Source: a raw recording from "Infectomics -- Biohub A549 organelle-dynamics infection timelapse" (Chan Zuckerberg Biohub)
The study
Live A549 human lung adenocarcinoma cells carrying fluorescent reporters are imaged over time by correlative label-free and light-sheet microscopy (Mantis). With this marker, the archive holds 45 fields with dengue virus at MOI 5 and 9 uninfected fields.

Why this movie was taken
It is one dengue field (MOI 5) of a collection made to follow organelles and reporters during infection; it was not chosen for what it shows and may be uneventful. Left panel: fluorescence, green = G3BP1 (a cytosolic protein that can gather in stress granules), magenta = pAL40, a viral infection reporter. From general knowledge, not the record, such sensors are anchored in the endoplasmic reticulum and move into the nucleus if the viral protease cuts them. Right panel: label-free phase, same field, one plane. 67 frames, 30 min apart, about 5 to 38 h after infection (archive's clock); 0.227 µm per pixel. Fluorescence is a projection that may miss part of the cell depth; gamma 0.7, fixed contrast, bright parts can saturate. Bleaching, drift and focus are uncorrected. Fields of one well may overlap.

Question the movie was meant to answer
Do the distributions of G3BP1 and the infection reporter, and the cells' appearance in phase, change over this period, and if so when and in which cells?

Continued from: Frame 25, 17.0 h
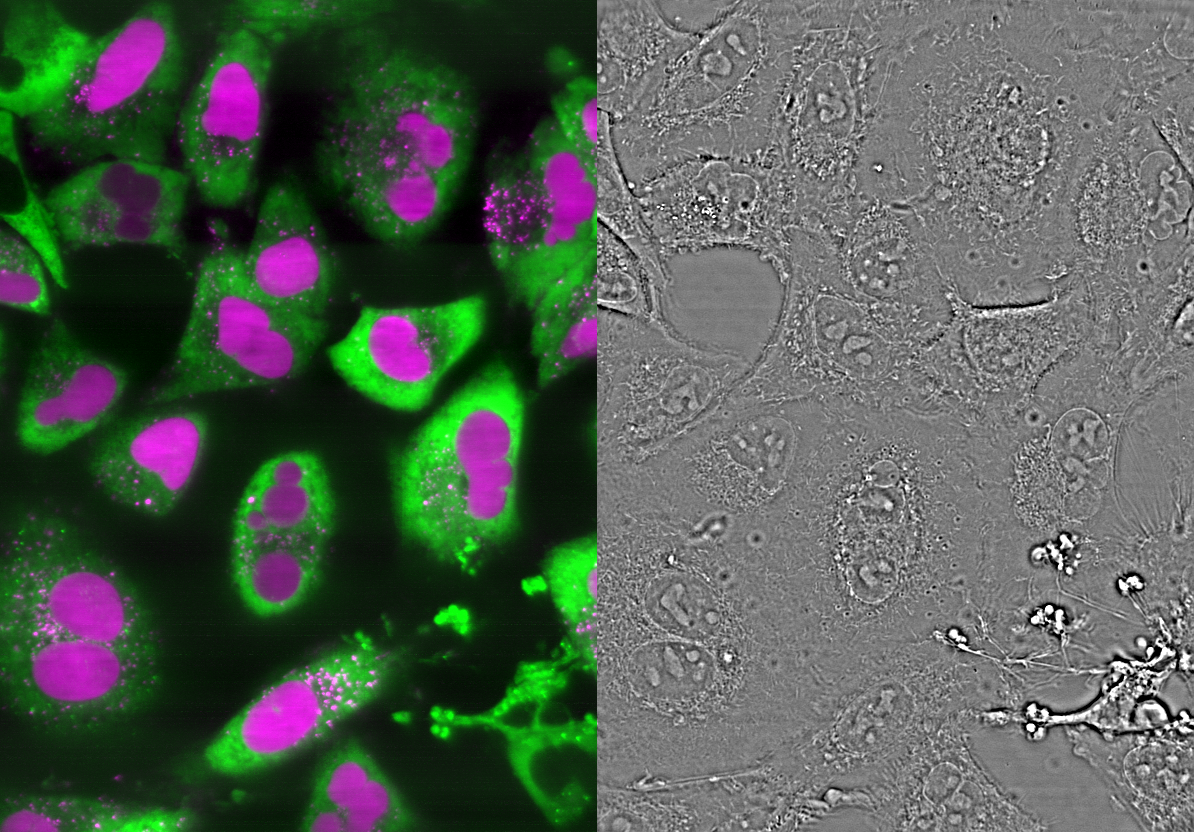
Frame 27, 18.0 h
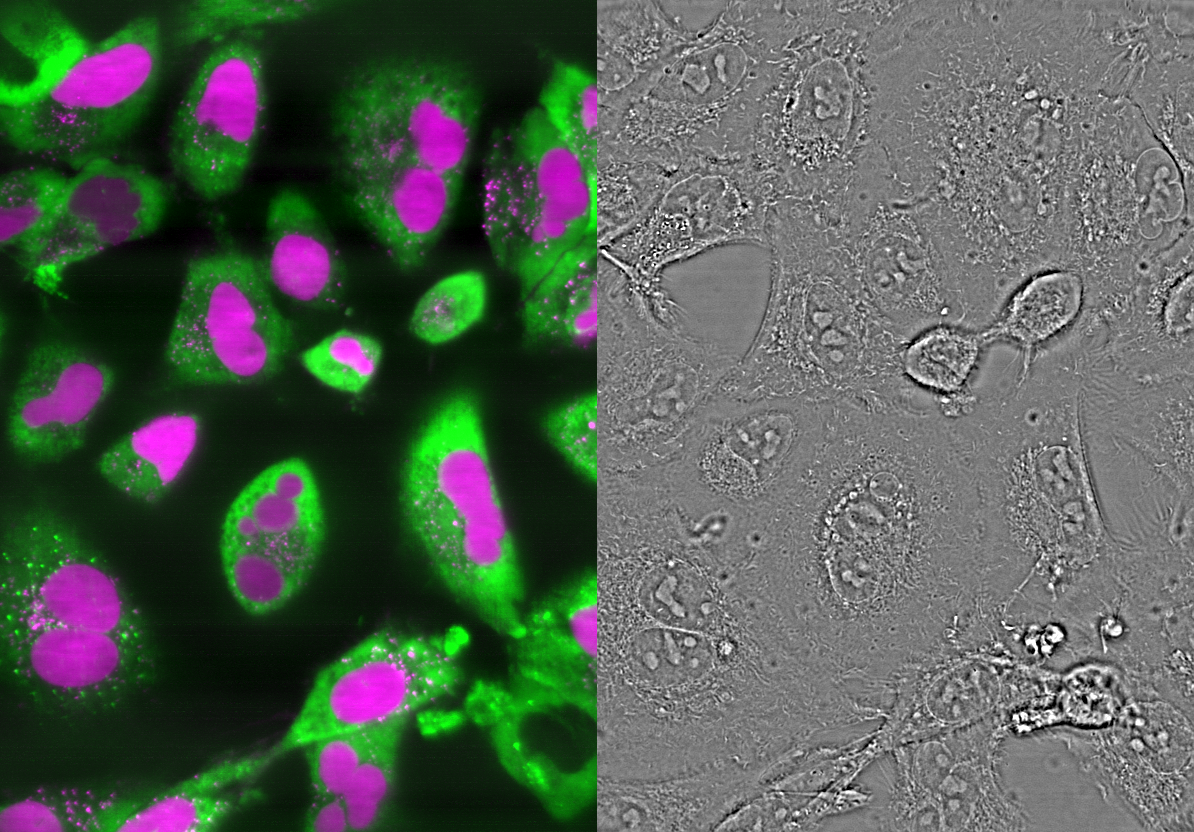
A third reporter-positive cell, the bright polygonal one, now divides, so cells with probable protease activity are still completing mitosis this late. It is flat at 17 h. By 17.5 h it is a sphere on retraction fibres, with reporter mixed through the G3BP1-filled cytoplasm around dim, condensed chromosomes. By 18 h two daughters remain joined by a bridge. Only one shows a bright nucleus; the other may be lagging in import, or its nucleus may lie outside the imaged depth.

The large lower binucleate cell, rich in nuclear reporter since about 9 h, builds many G3BP1 foci, sparse at 17 h and prominent by 18 h, mostly separate from its reporter puncta. These candidate stress granules suggest that any viral suppression of the response is incomplete here.

Nuclear reporter also rises further in the lobed-nucleus cell, while the vesicle-filled and compact cells stay modest. The dead cell's beaded processes collapse into a clump against its neighbours; G3BP1 persists in the fragments, and engulfment is not evident.

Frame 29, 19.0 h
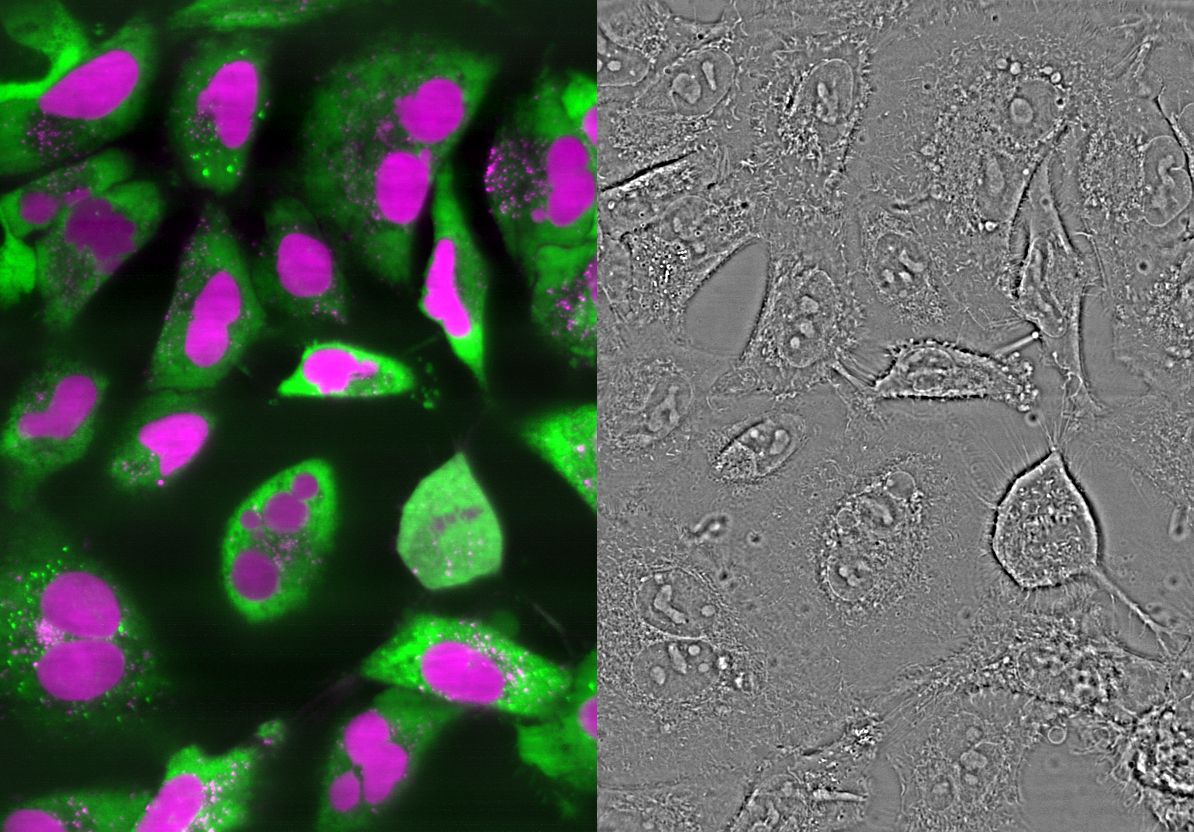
A fourth reporter-positive cell, the lobed-nucleus one, enters mitosis: its nucleus is intact at 18.5 h, and by 19 h the cell has drawn in on retraction fibres around a dim, gappy chromosome band, probably a plate still aligning. Soluble reporter now fills its cytoplasm, but puncta persist as separate spots, so they are probably a pool that nuclear envelope breakdown does not release, such as aggregates or lysosomal material.

In the previous pair of daughters, the second nucleus has become bright by 18.5 h, making late import or lost depth the likely reason for its dimness. Both respread and pull apart, still joined by a thin strand.

G3BP1 foci appear by 18.5 h in a reporter-rich cell near the top, then look fewer and larger, while the lower binucleate cell keeps its foci. Stress-granule assembly thus also remains staggered.

The dark-nucleus neighbour of the dead cell retracts into a ragged, refractile mass, so its survival is now doubtful. The adjacent bright-nucleus cell moves into the vacated space; whether it engulfs fragments is unclear.

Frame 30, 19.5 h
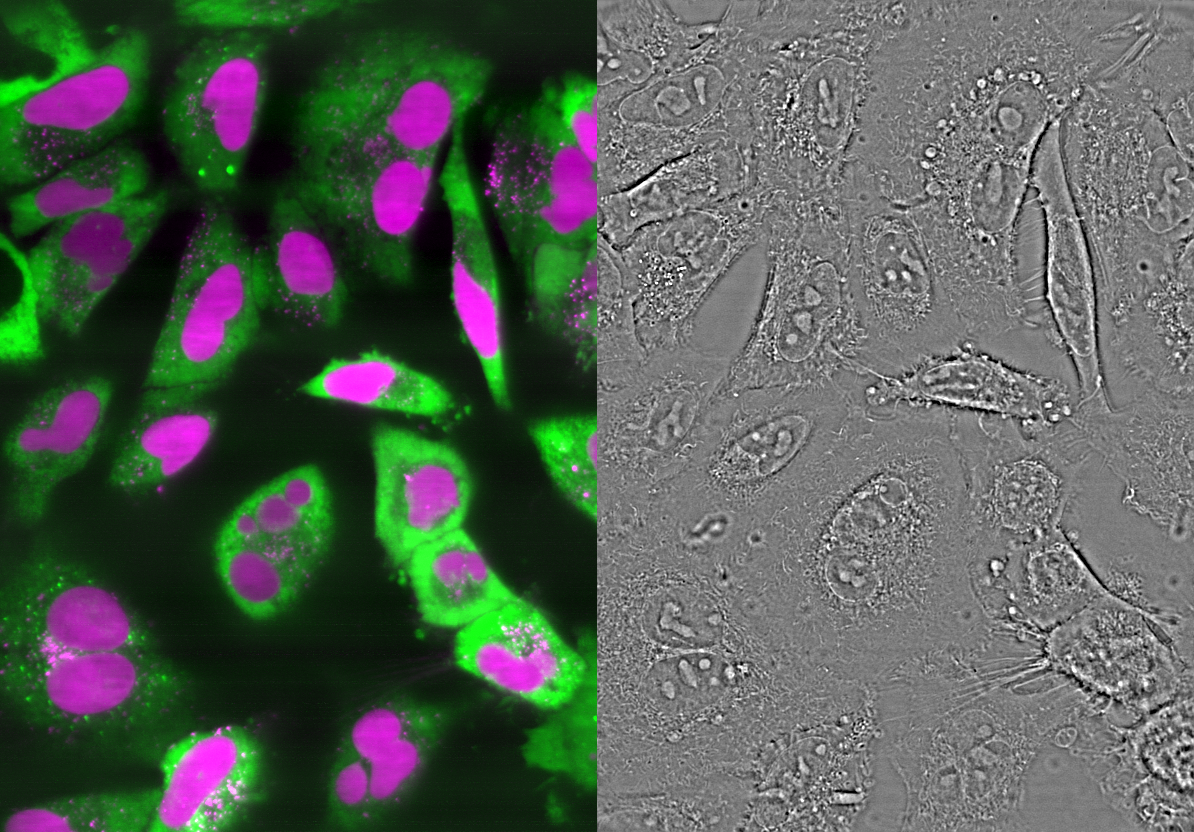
The lobed-nucleus cell completes mitosis within this half hour, so the gappy chromosome band at 19 h was close enough to alignment for anaphase to follow quickly. Two daughters now lie side by side with small blebs at their edges. Both have rebuilt nuclei that concentrate reporter again, though less strongly than most neighbours, probably because import is still under way. The lower daughter's nucleus is notched, with reporter puncta in the notch, which could be where organelles gather around the centrosome. Diffuse G3BP1 fills both daughters without clear foci.

The bright-nucleus cell beside them contracts, leaving retraction fibres, and its oval nucleus becomes indented next to clustered puncta. It keeps its nuclear reporter, so this looks like cytoskeletal reshaping rather than mitotic entry.

The earlier daughter pair loses its visible connecting strand, and one sister elongates into a spindle; abscission is likely but not resolved. In the reporter-rich upper cell, G3BP1 is now mainly in two prominent foci, consistent with fusion or partial disassembly. The lower binucleate cell retains its scattered foci.

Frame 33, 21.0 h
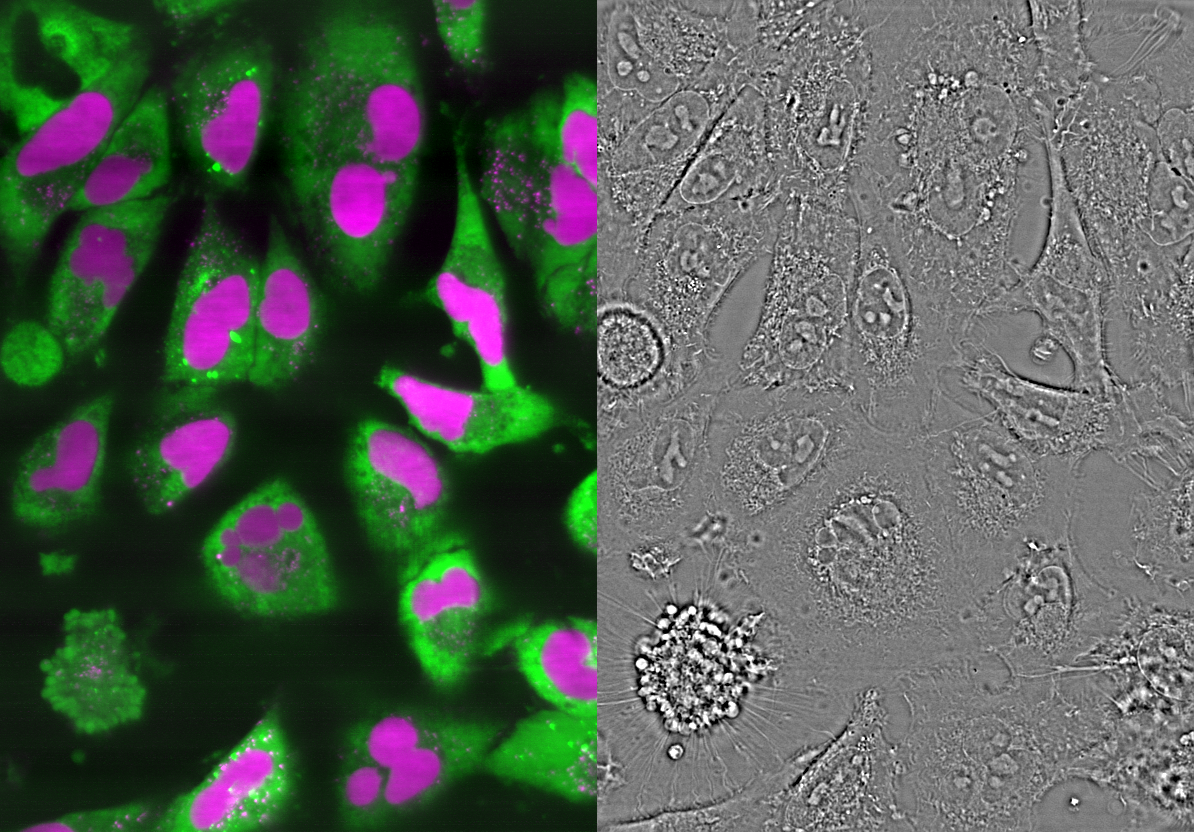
The large lower binucleate cell, with reporter in its nuclei since about 9 h, undergoes an abrupt collapse whose meaning is still open. It is flat with two distinct nuclei at 20.5 h; by 21 h it is a blebbed, refractile mass on long radial retraction fibres. Its reporter signal falls about eightfold while its G3BP1 signal hardly changes, so the cell body has not lysed, but both nuclei have lost their contents or moved out of the imaged depth. Death by blebbing would fit; so would a disturbed mitosis, because dividing cells here also lose much of their reporter signal as it disperses at nuclear envelope breakdown. No chromosome plate is visible to decide. Its G3BP1 foci were already sparser from 19.5 h, so granule loss precedes the collapse, as in the earlier cell that died, without showing cause.

Candidate stress granules meanwhile appear in the elongated bright-nucleus cell beside a daughter of the first division by 20 h and enlarge by 21 h; in the upper cell they reappear in several places, so its two-focus stage was not the end of disassembly.

The newest daughters brighten their nuclei by 20 h and spread apart, completing reporter reimport. At the left edge, a reporter-poor cell rounds by 21 h, either entering mitosis or detaching.

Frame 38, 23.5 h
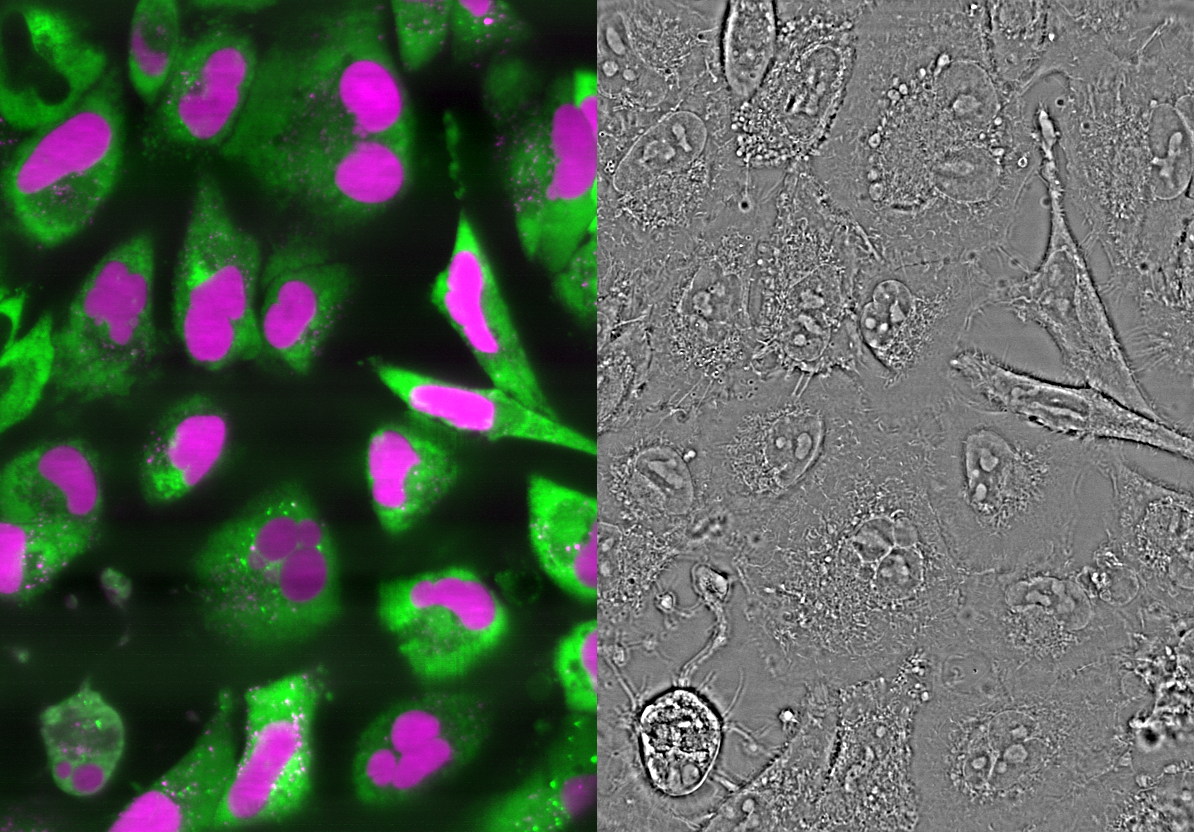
The large lower cell behaves less like a completed death than a failed attempt to divide or recover. Its blebbed mass stays compact at 21.5 h, pushes out irregular lobes and processes by 22–22.5 h, then becomes a smooth, vacuolated body by 23 h. It keeps G3BP1 and regains reporter in small round nuclei of unequal size, far dimmer in total than before. Reimport into rebuilt nuclei would fit a disturbed mitosis without successful division; a dying cell with remnant nuclei remains possible.

The reporter-poor cell that rounded at the left edge blebs at 21.5 h and respreads with a dark nucleus, so it did not simply detach. This fits mitotic exit, although division is not clearly seen.

G3BP1 foci also turn over. They dissolve in both upper reporter-rich cells by about 23 h; the elongated one is left with a single dense G3BP1 patch beside its nucleus, larger and softer than a granule. The once vesicle-filled cell with dim, multilobed nuclei assembles candidate stress granules at 21.5 h that thin out from 23.5 h. At the lower margin, a reporter-positive cell beside the bright elongated one carries fine foci by 23.5 h, so these responses remain asynchronous.

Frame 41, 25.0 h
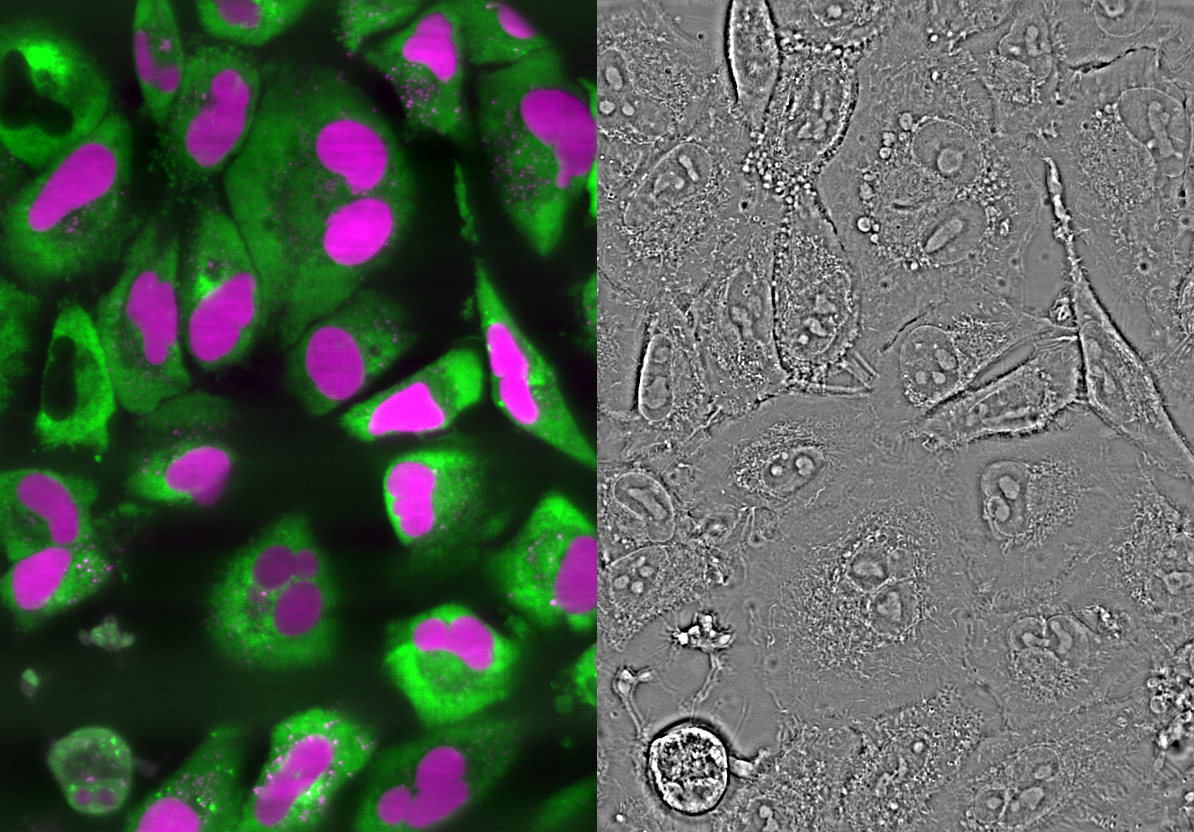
Traction changes in the motile cells and one resolving stress-granule response mark this interval. At 25 h the whole field also shifts by about 7 µm, so only movement relative to neighbours counts. In the multilobed-nucleus cell, G3BP1 foci shrink at 24 h and are nearly gone by 25 h as the surrounding cytosol brightens, consistent with disassembly returning G3BP1 to the diffuse pool. The reporter-positive cell at the lower margin still has foci; in its bright elongated neighbour, reporter puncta over dense cytosol make foci hard to score.

The bright spindle cell abruptly withdraws its long process between 24 and 24.5 h. Its rod-like nucleus becomes a wedge, as expected when adhesion and tension are lost, and small G3BP1-containing fragments remain near its other end. Its bright neighbour narrows and creeps away by several micrometres, drawing out a thin tail. The large upper binucleate cell and its neighbours become closely apposed.

Two cells toward the left edge have dark nuclei, but they show almost no reporter in the cytoplasm either, so they probably express too little to report infection. The rounded, vacuolated lower cell has neither respread nor recovered nuclear reporter, and its G3BP1 looks weaker, shifting the balance back toward slow death, perhaps after failed mitosis.

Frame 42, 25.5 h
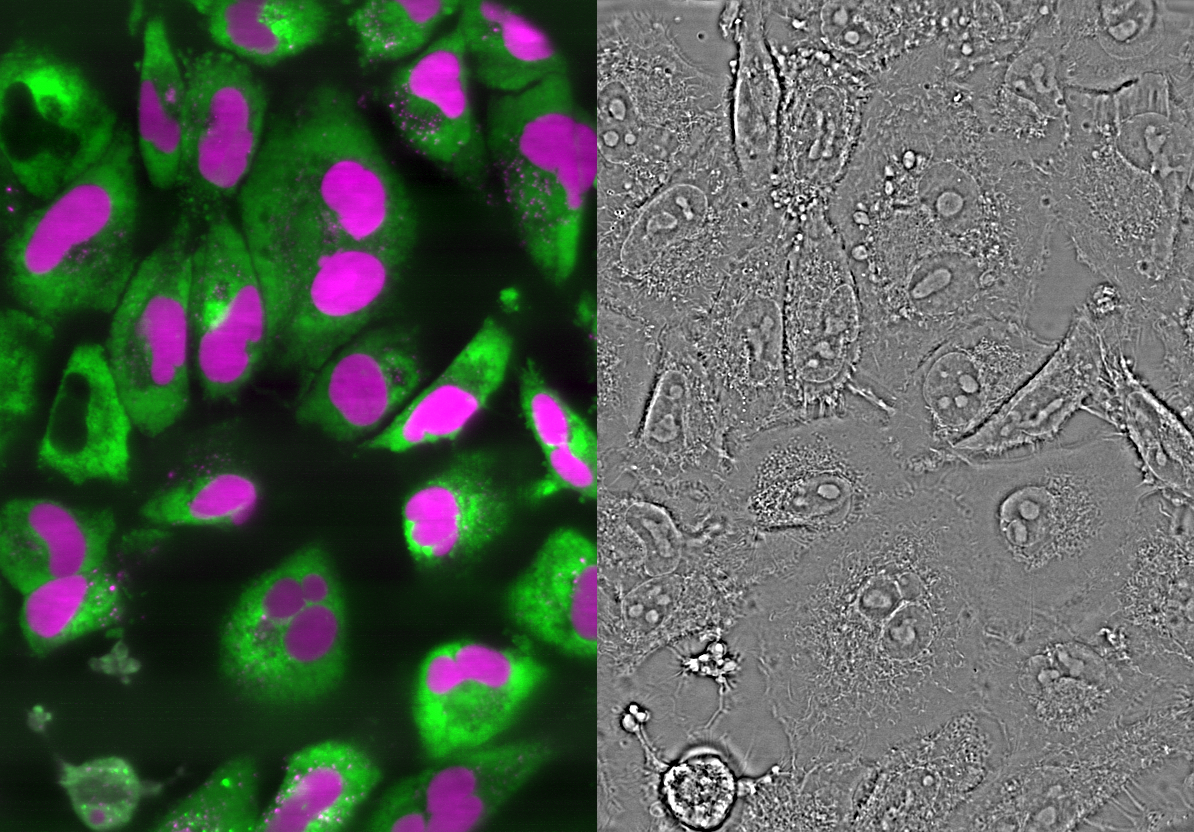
Traction and adhesion turn over quickly in the two bright cells at the right. The narrow one releases the thin tail it was drawing out: its rear snaps up into a short, ragged-edged body on retraction fibres, and a small G3BP1-containing piece left above is probably torn-off tail, though it could be one of the earlier fragments. Its nucleus, already waisted, now looks like two ovals joined by a thin neck, probably squeezed by the contracting cortex; both parts keep strong reporter, so this is not mitosis. Its neighbour, compact at 25 h, re-extends into a spindle toward the vacated space, and its wedge-shaped nucleus becomes oval again, showing that its collapse was a passing loss of tension.

In the bright-nucleus cell below them, the nucleus rounds up as G3BP1 condenses: dense bodies gather against the nuclear rim and many fine granules appear in the cytoplasm on the other side. Phase shows no blebs there, so these are candidate stress granules, some larger and more clustered than those in other cells.

Scattered G3BP1 foci persist in the reporter-positive cell at the lower margin, while the multilobed-nucleus cell stays diffuse. The two cells at the left with almost no reporter stay dark, and the vacuolated cell shows no recovery.

